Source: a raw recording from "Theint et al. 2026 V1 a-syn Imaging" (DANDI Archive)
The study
Lewy body dementias involve alpha-synuclein aggregates in cortical neurons and impaired visual perception. Thy1-jRGECO1a mice were injected in primary visual cortex (V1) with alpha-synuclein pre-formed fibrils, which seed aggregates, or a control solution, then imaged awake through a cranial window over the following months. The authors ask how this pathology affects spontaneous and visually evoked activity.

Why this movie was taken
It is one recording of many, not chosen for its content, and may be uneventful. The mouse is awake and head-fixed before a black screen, 7 months after injection; the file does not say which injection it received. The field is upper-layer V1. jRGECO1a is a red calcium indicator that brightens in neurons and their processes when they fire; it does not report aggregates. Left: fluorescence, fixed contrast. Right: same field, dF/F above each pixel's 30th percentile, black 0% to white +61%; faint flickering grain is photon noise. Pixels 1.1 µm. There are 150 frames, 0.4 s apart (four 10 Hz frames averaged), 0 to 59.6 s, excerpted from a 3000-frame recording. Frames are rigidly aligned and smoothed; motion in depth remains and brief events are blurred. No stimulus times.

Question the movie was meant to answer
What spontaneous calcium activity occurs in this field, where, when, and how often?

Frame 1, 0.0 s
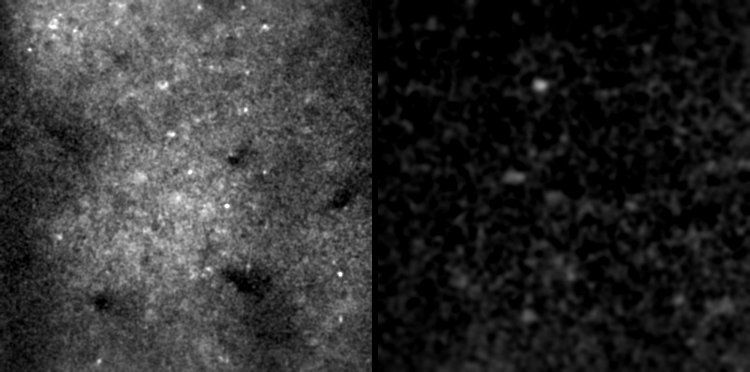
Layer 2/3 or nearby upper-layer V1 is seen here as a dense mesh of jRGECO1a-expressing dendrites, axons and cell bodies, most of them too fine to resolve, so they merge into a diffuse glow. Blood vessels crossing the tissue contain no indicator and probably account for the dark gaps and shadows. The small, sharp bright points may be jRGECO1a trapped in lysosomes, which is reported in Thy1-jRGECO1a mice [PMC6181368], lipofuscin, or brightly labelled processes; one frame cannot separate them.

When a cortical neuron spikes, voltage-gated channels admit calcium, jRGECO1a binds it and brightens, and the signal decays as calcium is pumped out and unbinds. In V1 of anaesthetised Thy1-jRGECO1a lines the measured half-decay was only about 0.11 to 0.18 s [PMC6181368], so one brief burst can be largely over within a frame or two. In awake V1 without patterned input, recurrent drive and arousal still produce spontaneous firing, typically sparse in upper layers. The study asks whether seeded alpha-synuclein alters that firing, but this animal's injection is unknown and aggregates are not labelled.

At this moment the network is mostly quiet. One compact spot stands clearly above its own baseline and matches a bright structure in the fluorescence image, so it is probably an active cell body or a thick process. A second, weaker, elongated patch below it may be another neuron active or recovering. Because recording is already under way, their onsets are unseen. Neighbouring tissue stays near baseline, arguing against a field-wide synchronous event.

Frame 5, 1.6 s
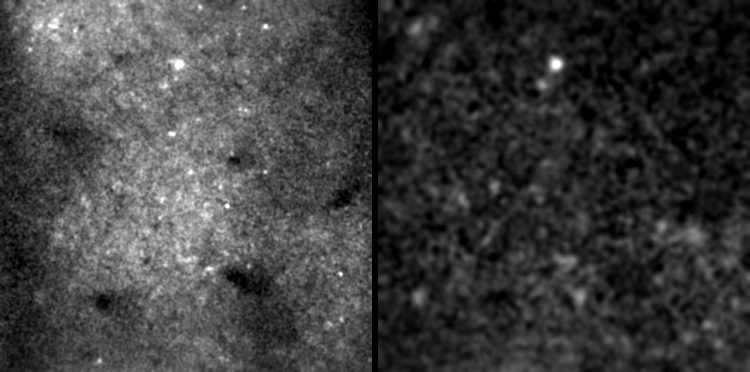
Individual upper-layer neurons are firing briefly at different times, while the surrounding neuropil rises and falls as a whole. At 0.4 s the cell active at the start is still bright, joined by compact sources near the upper left corner and right edge and a weaker patch at the lower right. By 0.8 s almost all have faded, as fast calcium clearance in Thy1-jRGECO1a neurons allows. A neighbour about 25 µm from the first cell then brightens at 1.2 s and remains bright at 1.6 s, suggesting a burst or sustained firing rather than one spike. The first cell is only weakly raised again.

The diffuse signal dips to about 8% below its average at 0.8 s and is about 6% above it by 1.6 s, over the whole field, with diffuse patches and a thin oblique line, probably a dendrite or axon. The persistent bright points keep their light through this swing, which favours pooled synaptic and axonal calcium under shared drive over a focal change. In mouse V1, stimulus-independent neuropil fluctuations are known to be coherent across the cortical surface [PMC5519560]. The weak elongated patch noted at the start did not persist, so its neuronal identity remains doubtful.

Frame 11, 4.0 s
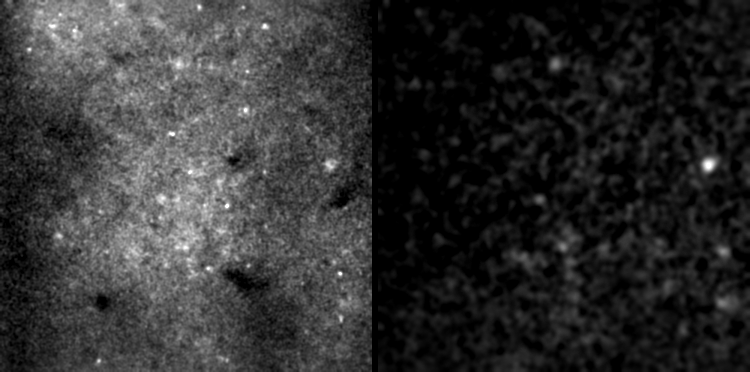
Activity passes between individual neurons here, with no shared population burst. The neighbour that came on at 1.2 s stays bright through 3.2 s, is only a little dimmer at 3.6 s, and lingers at about half its peak at 4.0 s. More than two seconds far outlasts the decay expected after one spike, so repeated firing is likely. A small dip at 2.0 s may be a brief slackening of that firing.

Two more central sources, about 15 µm apart, each light up for a single frame: one at 2.0 s and a stronger one at 2.4 s, by which time the first is gone. They are probably neighbouring cells that fire one short burst each in succession. A faint elongated streak beside the lower vessel at 2.8 s may be a dendrite. Weaker spots at 3.6 s do not last.

At 4.0 s the right-edge cell that fired at 0.4 s, only faintly raised at 3.6 s, brightens strongly while the neuropil dims, mostly on the opposite side. A general brightness change cannot explain that, so it is probably firing a second time.

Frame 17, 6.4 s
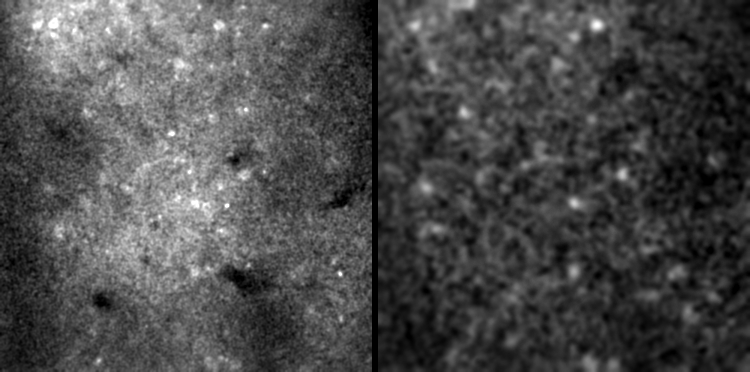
Neurons here fire in overlapping but separately timed episodes, and a more diffuse rise follows at the end. A cell toward the upper left is faint at 4.8 s, strong at 5.2 s, peaks at 5.6 s and is nearly gone by 6.4 s, so it probably fired for about a second. The short tail on one side may be its proximal dendrite. A neighbour just below it comes up by 5.6 s and is still raised at 6.4 s, when the first has faded, so the two do not simply share one signal. A source beside the lower vessel is bright at 5.6 and 6.0 s, then weakens.

The right-edge cell fades by 5.2 s, is near baseline at 5.6 s and returns at 6.0 s, which suggests a further burst, its third since the recording began.

At 6.4 s neuropil brightens to about 11% above its average, most in the upper left, with several compact spots and a thin curved process. The vessels keep their outline within noise, so shared synaptic drive is the simpler cause. Fine structure does match the average least well at this moment, so a slight movement of the tissue may accompany the rise, perhaps because the animal moved.

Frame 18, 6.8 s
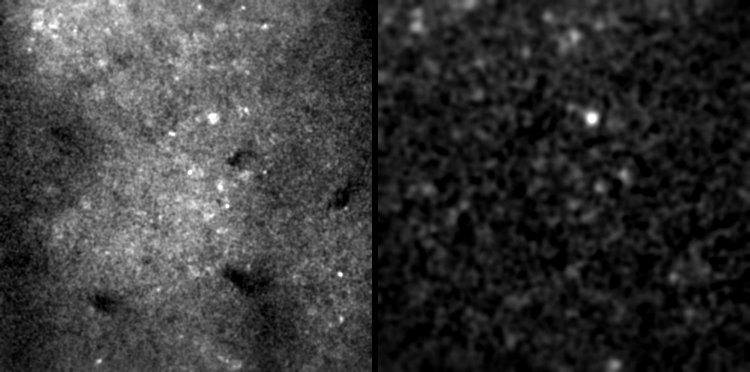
One neuron in the upper-central tissue fires strongly while the tissue around it goes quieter. Its site was only slightly raised at 6.4 s. By 6.8 s it is the strongest signal in the field and a compact bright body in the fluorescence, so calcium rose within about 0.4 s, as expected from a short burst of spikes. A faint extension on one side may be its proximal dendrite. Because surrounding neuropil dims, a general brightening cannot explain this cell.

The diffuse rise at 6.4 s has largely gone, along with the curved process and most of the compact spots. Such a loss within 0.4 s is compatible with the 0.11 to 0.18 s half-decay measured in V1 of Thy1-jRGECO1a mice [PMC6181368], so a brief pulse of shared drive that has ended can account for it. Fine structure is still slightly unsettled here, so a small tissue movement may have added to the change. Weak sources remain near the upper edge and beside the central vessel, but their firing is uncertain.

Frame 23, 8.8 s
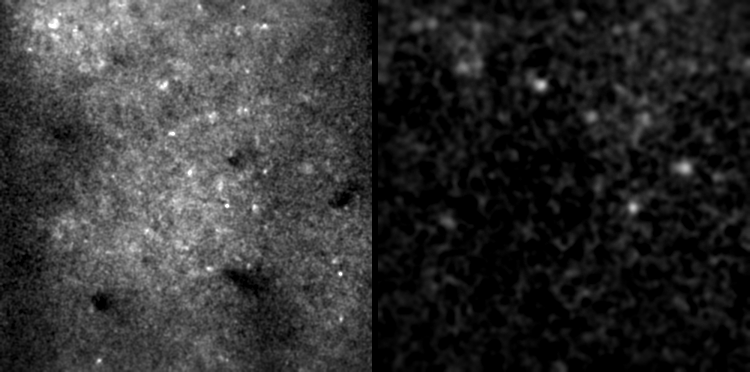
Firing moves from one upper-layer neuron to others, with a quiet gap between. The upper-central cell stays bright at 7.2 s, is at about half its peak at 7.6 s and near baseline by 8.0 s. That decline over more than a second is slower than calcium clearance and jRGECO1a unbinding alone, so the burst probably tapered off with further spikes.

A second neuron, up and to the left of the first, is undetectable at 7.6 s, strong at 8.0 s, peaks at 8.4 s and has clearly weakened by 8.8 s. It occupies the site of the cell that was bright at the very start, so this is probably the same neuron in a new and stronger episode. Its rise over two frames suggests several spikes, and the short tail on one side may be a proximal dendrite. It starts after the upper-central cell has faded, but one such sequence does not show a connection.

A source near the upper right edge appears only at 8.4 s. At 8.8 s two more brighten to the right of the central vessel while the neuropil is dimmer, so they probably reflect local activity.

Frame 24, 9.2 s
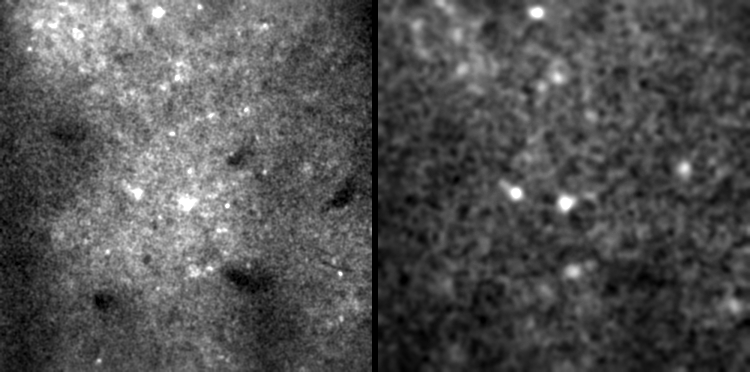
Several upper-layer neurons now brighten within the same 0.4 s, the closest thing so far to coincident firing. Two compact bodies left of the central vessel, both at baseline at 8.8 s, become the strongest signals together with a source at the upper edge. The tapered extension from the left body is probably its proximal dendrite, so calcium may be raised in both soma and process. Weaker sources appear near the lower vessel and toward the upper centre.

Neuropil also rises over the whole field, to about 15% above its average and somewhat more in the upper tissue, the largest swing so far. The vessels keep their outline within noise and the persistent bright points do not brighten with it, so shared synaptic drive recruiting both neuropil and a few cells is the likeliest explanation; a small focal contribution cannot be excluded. Even so, only a handful of cells join in, which falls short of a population burst.

The neuron that peaked at 8.4 s keeps fading although its surroundings brighten, consistent with calcium clearance. Of the two sources right of the central vessel, one persists and the other vanishes, so they are separately active.

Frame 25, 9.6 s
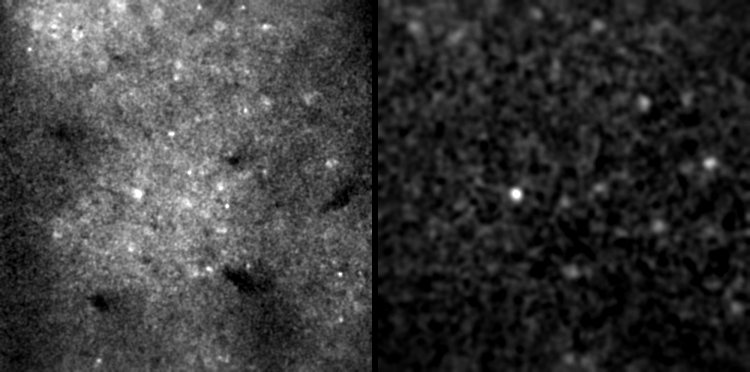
The apparent coincident firing at 9.2 s breaks up, leaving one neuron clearly active beside the central vessel. The left of the two bodies there stays strongly bright while the neuropil dims, so further spikes are probably renewing its calcium; at this line's clearance speed a single burst would have faded more. Its tapered extension has almost gone, and a thin dendrite can clear calcium faster than the soma.

The right body drops from near the top of the scale to faint within 0.4 s, and the upper-edge source nearly disappears. With a half-decay of 0.11 to 0.18 s reported in V1 of Thy1-jRGECO1a mice [PMC6181368], such a drop is what a burst that has simply stopped would give. The field-wide rise has mostly gone as quickly.

Different compact sources brighten toward the right. The strongest lies above the right-hand vessel and is the right-edge cell that already fired at 0.4, 4.0 and 6.0 s. It is a separate site from the source that persisted there at 9.2 s, now nearly gone. These cells probably start to fire as the shared rise ends.

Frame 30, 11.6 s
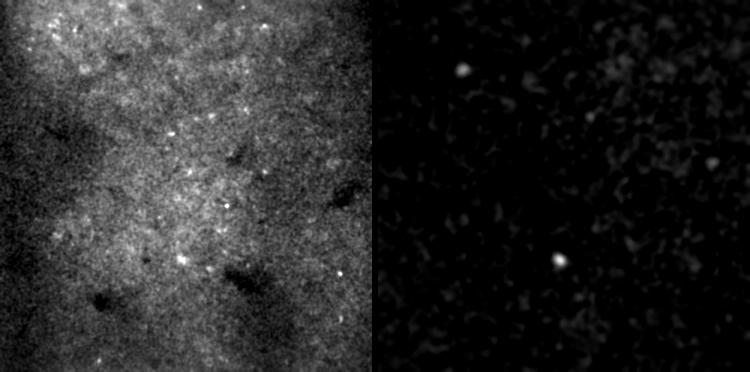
Upper-layer neurons keep firing in short, staggered episodes, with different cells taking over within a second. An upper-edge cell becomes the strongest signal at 10.0 s, dims through 10.8 s, brightens again at 11.2 s and is lost by 11.6 s, so it probably fired twice. Two upper-left cells overlap at 10.4 s, but the one that started first fades first, so they do not share one signal; the later one is the neuron that peaked at 8.4 s, active again at a lower level.

Two cells near the central vessel brighten together at 10.8 s and are nearly gone by 11.2 s, too brief to establish coordinated firing. The upper-central neuron of 6.8 s reappears for one frame at 11.2 s. By 11.6 s a neuron left of the lower vessel, faint at 11.2 s, is strong although neuropil is dim almost everywhere, which favours local spiking over general brightening. Another upper-left cell, the one that led at 5.2 s, also rises over these two frames.

The body beside the central vessel that stayed bright at 9.6 s is down to less than half by 10.0 s and gone by 10.4 s, a normal end to a burst. The right-edge cell fades over a similar time.

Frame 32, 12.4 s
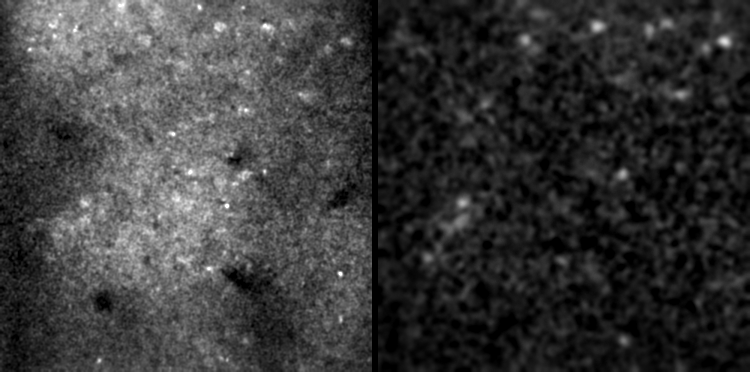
The two neurons active at 11.6 s fall silent, and a scattered set of others brightens. The cell left of the lower vessel falls by roughly half at 12.0 s and is near baseline by 12.4 s, a fall slow enough for a few last spikes. The upper-left cell is lost completely by 12.0 s despite slightly brighter neuropil, as quick calcium clearance after a brief burst allows.

At 12.4 s about nine compact sources are up at once, the most so far, along the upper edge, beside the central vessel and in the left tissue, where an elongated patch next to a bright body could be a dendrite or a second cell. The brightest is a cell near the upper right edge. One of its upper-edge neighbours was already faintly raised at 12.0 s, so they do not all start together. The upper-edge cell that fired at 10.0 s is among them. Neuropil rises over the whole field in the same frame, so shared drive may be recruiting them, but independent firing of many cells would occasionally overlap this much.

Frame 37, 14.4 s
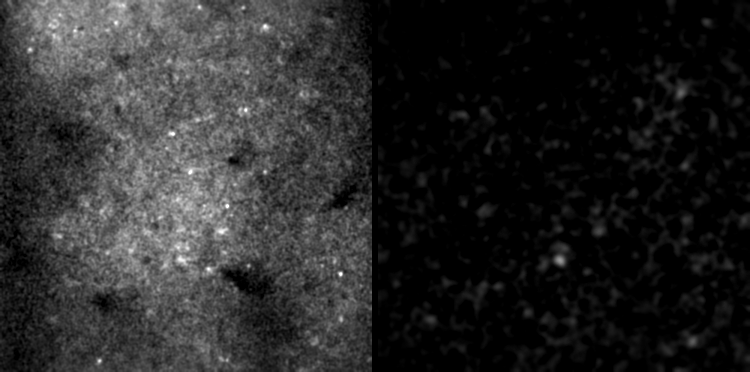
One neuron near the upper right edge fires in a clear episode, and then the field falls almost quiet. Already raised at 12.4 s, it becomes the strongest signal at 12.8 s although the neuropil dims, stays bright at 13.2 s, and is faint by 13.6 s. That rise against its surroundings favours a burst lasting about a second, and the sharp fall fits calcium clearance once firing stops. Upper-edge neighbours just to its left stay moderately raised over the same frames, so their overlap could reflect shared drive.

Other sources are briefer. The left-hand group from 12.4 s is gone by 12.8 s. Several small bodies around and below the central vessel brighten at 13.2 s, but only one remains weakly visible at 13.6 s. Losses of this kind within 0.4 s are within reach of this indicator in Thy1 mice, so they can be single short bursts.

The weak, diffuse neuropil rise at 14.0 s turns into a dip below average by 14.4 s, so shared drive probably falls away quickly. The cell left of the lower vessel that fired at 11.6 s nonetheless brightens again then, suggesting a second local burst.

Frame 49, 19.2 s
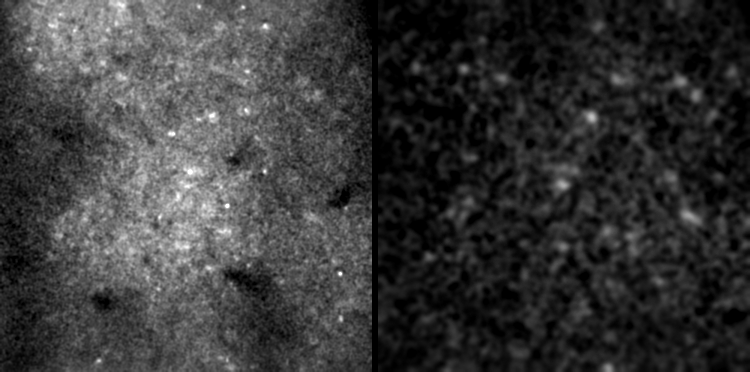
Upper-layer neurons keep firing sparsely, and some of the same cells return after a near-silent spell at 14.8 to 16.4 s, when little but one small source in the left tissue stands out at 16.0 s. The cell left of the lower vessel is bright at 14.4 s, at baseline from 14.8 to 17.2 s, bright again at 17.6 s and gone by 18.0 s, so it fires separate short bursts. A cell near the upper right edge is strong at 17.6 s, weaker at 18.4 s and faint at 19.2 s even though neuropil then rises; a fade this slow suggests a few continuing spikes rather than clearance alone. A third neuron, right of the lower vessel, is as strong at 17.6 and 18.0 s and then drops out.

The upper-central cell of 6.8 s is weakly raised at 15.2 s, near baseline at 16.0 s, then up again from 17.2 s with peaks at 18.0 and 19.2 s, fitting intermittent spiking. Other compact sources and an elongated patch below the right-hand vessel, perhaps a dendrite, appear with a field-wide rise at 19.2 s. Vessel and bright-point structure is steady, so shared drive is the likelier cause of that rise.

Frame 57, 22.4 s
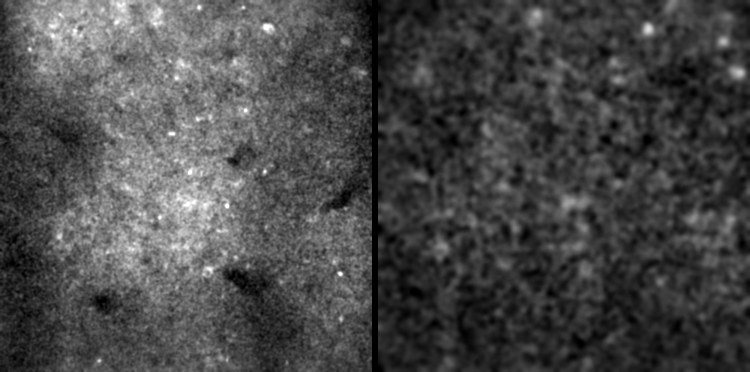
One neuron near the upper right edge produces the brightest long episode so far. It switches on at 20.0 s, is moderately raised at 20.4 s, very strong at 20.8 s, and stays near the top of the scale through 22.0 s while its surroundings remain dimmer. About 2.8 s from onset to half decay matches the neuron active from 1.2 to 3.6 s and far outlasts one spike's indicator decay, so repeated firing is likely; the short tail at 21.2 s may be a dendrite. By 22.4 s the cell has halved although neuropil rises, so its firing is ending.

Other neurons fire more briefly and at different times. The cell left of the lower vessel bursts again at 20.0 to 20.4 s. A left-central cell is strong at 20.8 s, weaker at 21.2 s and gone by 22.0 s. The elongated patch noted below the right-hand vessel at 19.2 s returns at 22.0 s as a compact bright body, so it was more likely a cell body than a dendrite.

At 22.4 s neuropil brightens to about 10% above its average, almost equally in every part of the field, and two right-edge sources appear. The right-hand vessel keeps its length and the bright points do not brighten with it, so shared drive is the likelier cause.

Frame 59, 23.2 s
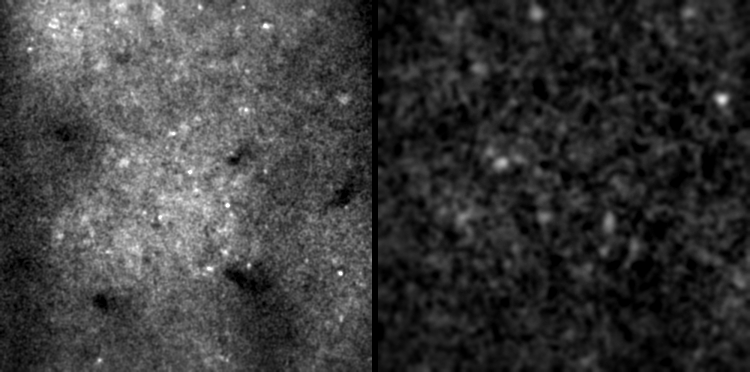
Single neurons take over again as the diffuse rise at 22.4 s ends. An upper-edge cell, already moderately raised then, becomes the strongest signal at 22.8 s while the neuropil dims, then falls back to a moderate level by 23.2 s. A rise against its surroundings followed by partial decay fits a short burst and calcium clearance.

A cell below and left of the central vessel also peaks at 22.8 s and is lost by 23.2 s, as one brief burst would be with this fast indicator. A right-edge neuron does the reverse: at baseline at 22.4 s, it is faint at 22.8 s and strong at 23.2 s, probably as spikes accumulate calcium. Sources in the left-central tissue and above the lower vessel appear only at 23.2 s and remain uncertain.

The long-active upper-right neuron continues fading to baseline. The two right-edge sources from 22.4 s mostly vanish in one frame together with the neuropil rise, which suggests that they shared its brief drive.

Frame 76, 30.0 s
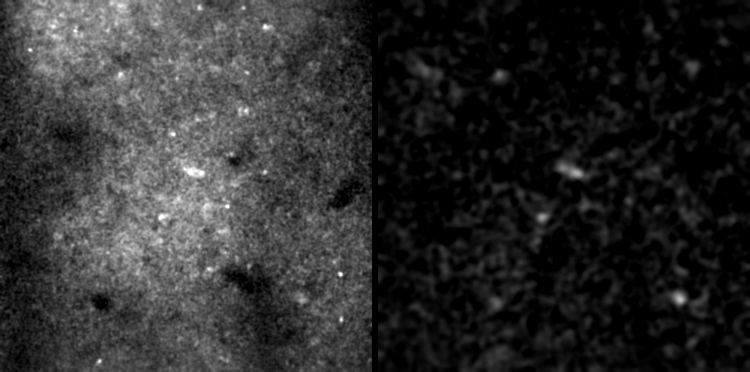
Two touching neurons above and left of the lower vessel alternate and then overlap, in some of the strongest firing so far. The lower one, active repeatedly since 11.6 s, bursts at 24.8 to 25.2 s. As it fades, its neighbour about 14 µm above rises, saturates the dF/F scale from 25.6 to 26.4 s and stands out in the fluorescence, staying saturated although the neuropil dims. At 26.8 and 27.2 s both are bright side by side. By 27.6 s the upper cell has dropped out within one frame, fitting quick calcium clearance once firing stops, while the lower one lingers weakly until 28.4 s. Their unequal timing shows two sources, not one cell and its glow.

Other cells fire singly or in passing overlap. The cell below the right-hand vessel fires at 24.0 s and again, very brightly, at 25.6 to 26.0 s. A cell left of the central vessel joins the pair at 24.8 s, and an upper-left cell is strong at 27.2 s. Neuropil is raised at 25.6 s mainly in the lower tissue around the pair, which may reflect local drive or their own processes.

Activity is low from 28.8 s. At 30.0 s an elongated signal left of the central vessel, perhaps a soma with its dendrite or two adjoining cells, and a body right of the lower vessel brighten against dim neuropil, suggesting local spiking.

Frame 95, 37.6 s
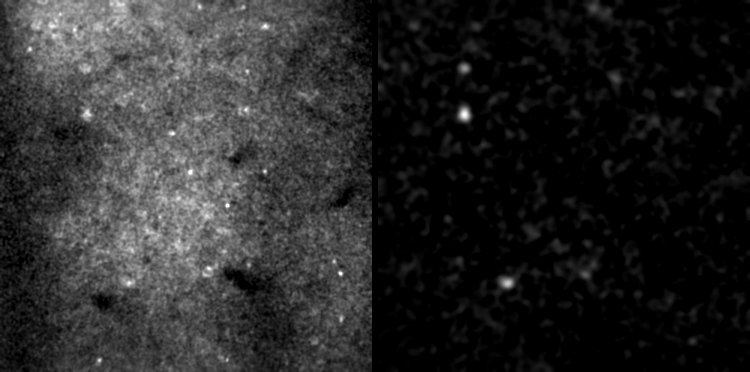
Upper-layer neurons continue to fire sparsely, with no population burst. The pair active at 30.0 s is silent by 31.2 s, when other small sources appear. The lower of the two touching cells near the lower vessel bursts strongly again at 31.6 to 32.0 s, and at 32.4 s a different cell to the upper right of the central vessel stands out for one frame.

At 33.6 s the diffuse signal drops about 11% in the upper tissue but only about 4% in the lower. The persistent bright points keep their light in both halves, so this is better read as regional loss of neuropil drive than as tissue tilt, and it is not network silence: two cells at the bottom edge rise by 33.2 s, peak together at 33.6 s and fade by 34.4 s.

The right-edge cell is strong from 34.8 to 35.6 s and gone by 36.4 s. An upper-left cell is moderately raised from 34.0 s, peaks at 35.6 s, is absent at 36.4 s and strongest at 37.6 s against dim surroundings, so it fires at least two bursts. A loose group between the central and lower vessels at 36.4 s is part of a brief increase to about nine active cells that is over by 37.6 s, when a neighbour above the upper-left cell and a lower-left cell are also bright, probably from local spiking.

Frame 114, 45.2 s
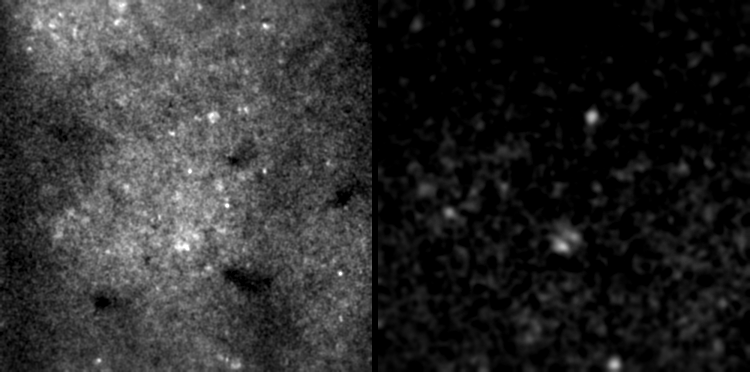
The upper-central neuron, first strong at 6.8 s, dominates this stretch, while activity elsewhere stays brief and scattered. Most cells bright at 37.6 s are silent by 38.8 s. The upper-central neuron is raised at 41.2 and 41.6 s, weak at 42.4 and 42.8 s, strong at 43.6 s, still visible at 44.0 s, off at 44.4 s and strong again at 45.2 s. Such returns within a second suggest a series of separate bursts rather than one decaying transient, and its visibility against dim neuropil argues against general brightening.

A bottom-edge cell is raised at 41.6 s, peaks at 42.4 s, is lost by 44.0 s and is bright again at 44.8 and 45.2 s, probably two bursts. A strong upper-left source at 40.0 s is gone by 41.6 s.

The diffuse signal falls about 10% across the whole field at 43.2 and 44.0 s, with a brief recovery between. Vessels and persistent bright points hold steady, so a short lapse of shared drive is more likely than a focal change. At 45.2 s neuropil is near average in the lower tissue but still low in the upper, and a cluster between the central and lower vessels brightens at the site of the neuron that saturated at 25.6 s, with a second lobe that may be an adjoining cell or process.

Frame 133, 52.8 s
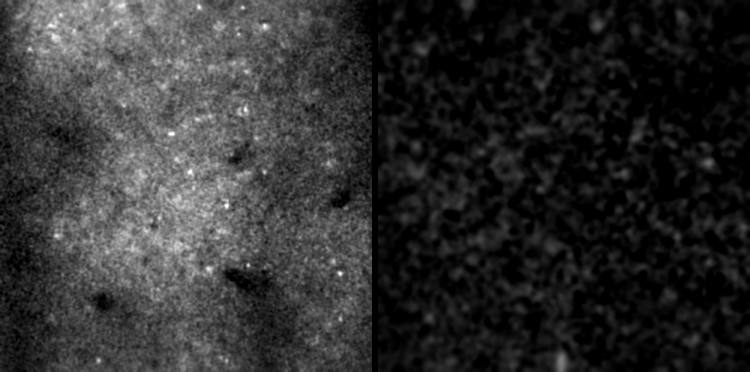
The upper-central neuron's run of bursts ends, after a moment when several cells fire together, and the network then drifts into one of its sparser states. At 46.0 s about eleven compact sources are up at once, the most of the minute so far. Besides the upper-central cell they include the neuron active at the very start, the upper-left cell of 5.2 s and cells along the right and left sides. Neuropil is only slightly raised, and by 46.4 s about half have gone, so this is at most a weak, brief coincidence; chance overlap of independent cells could reach it.

The upper-central cell is still strong at 46.4 s, then rises again at 47.2 and 48.0 s between weak frames and reaches baseline by 49.2 s. These returns point to scattered late bursts rather than one decaying transient. The cluster between the central and lower vessels is already gone at 45.6 s, fast but possible for this indicator.

Other cells then appear singly: a few on the right at 48.8 s, the right-edge cell at 50.8 s, and a compact body beside the central vessel at 51.6 s, strongest at 52.0 s and set against dim neuropil, so probably a short burst. By 52.8 s it is gone, leaving weak, patchy neuropil and a faint bottom-edge streak at a different site from the earlier cell there. Low-level shared input could produce that glow without much local firing.

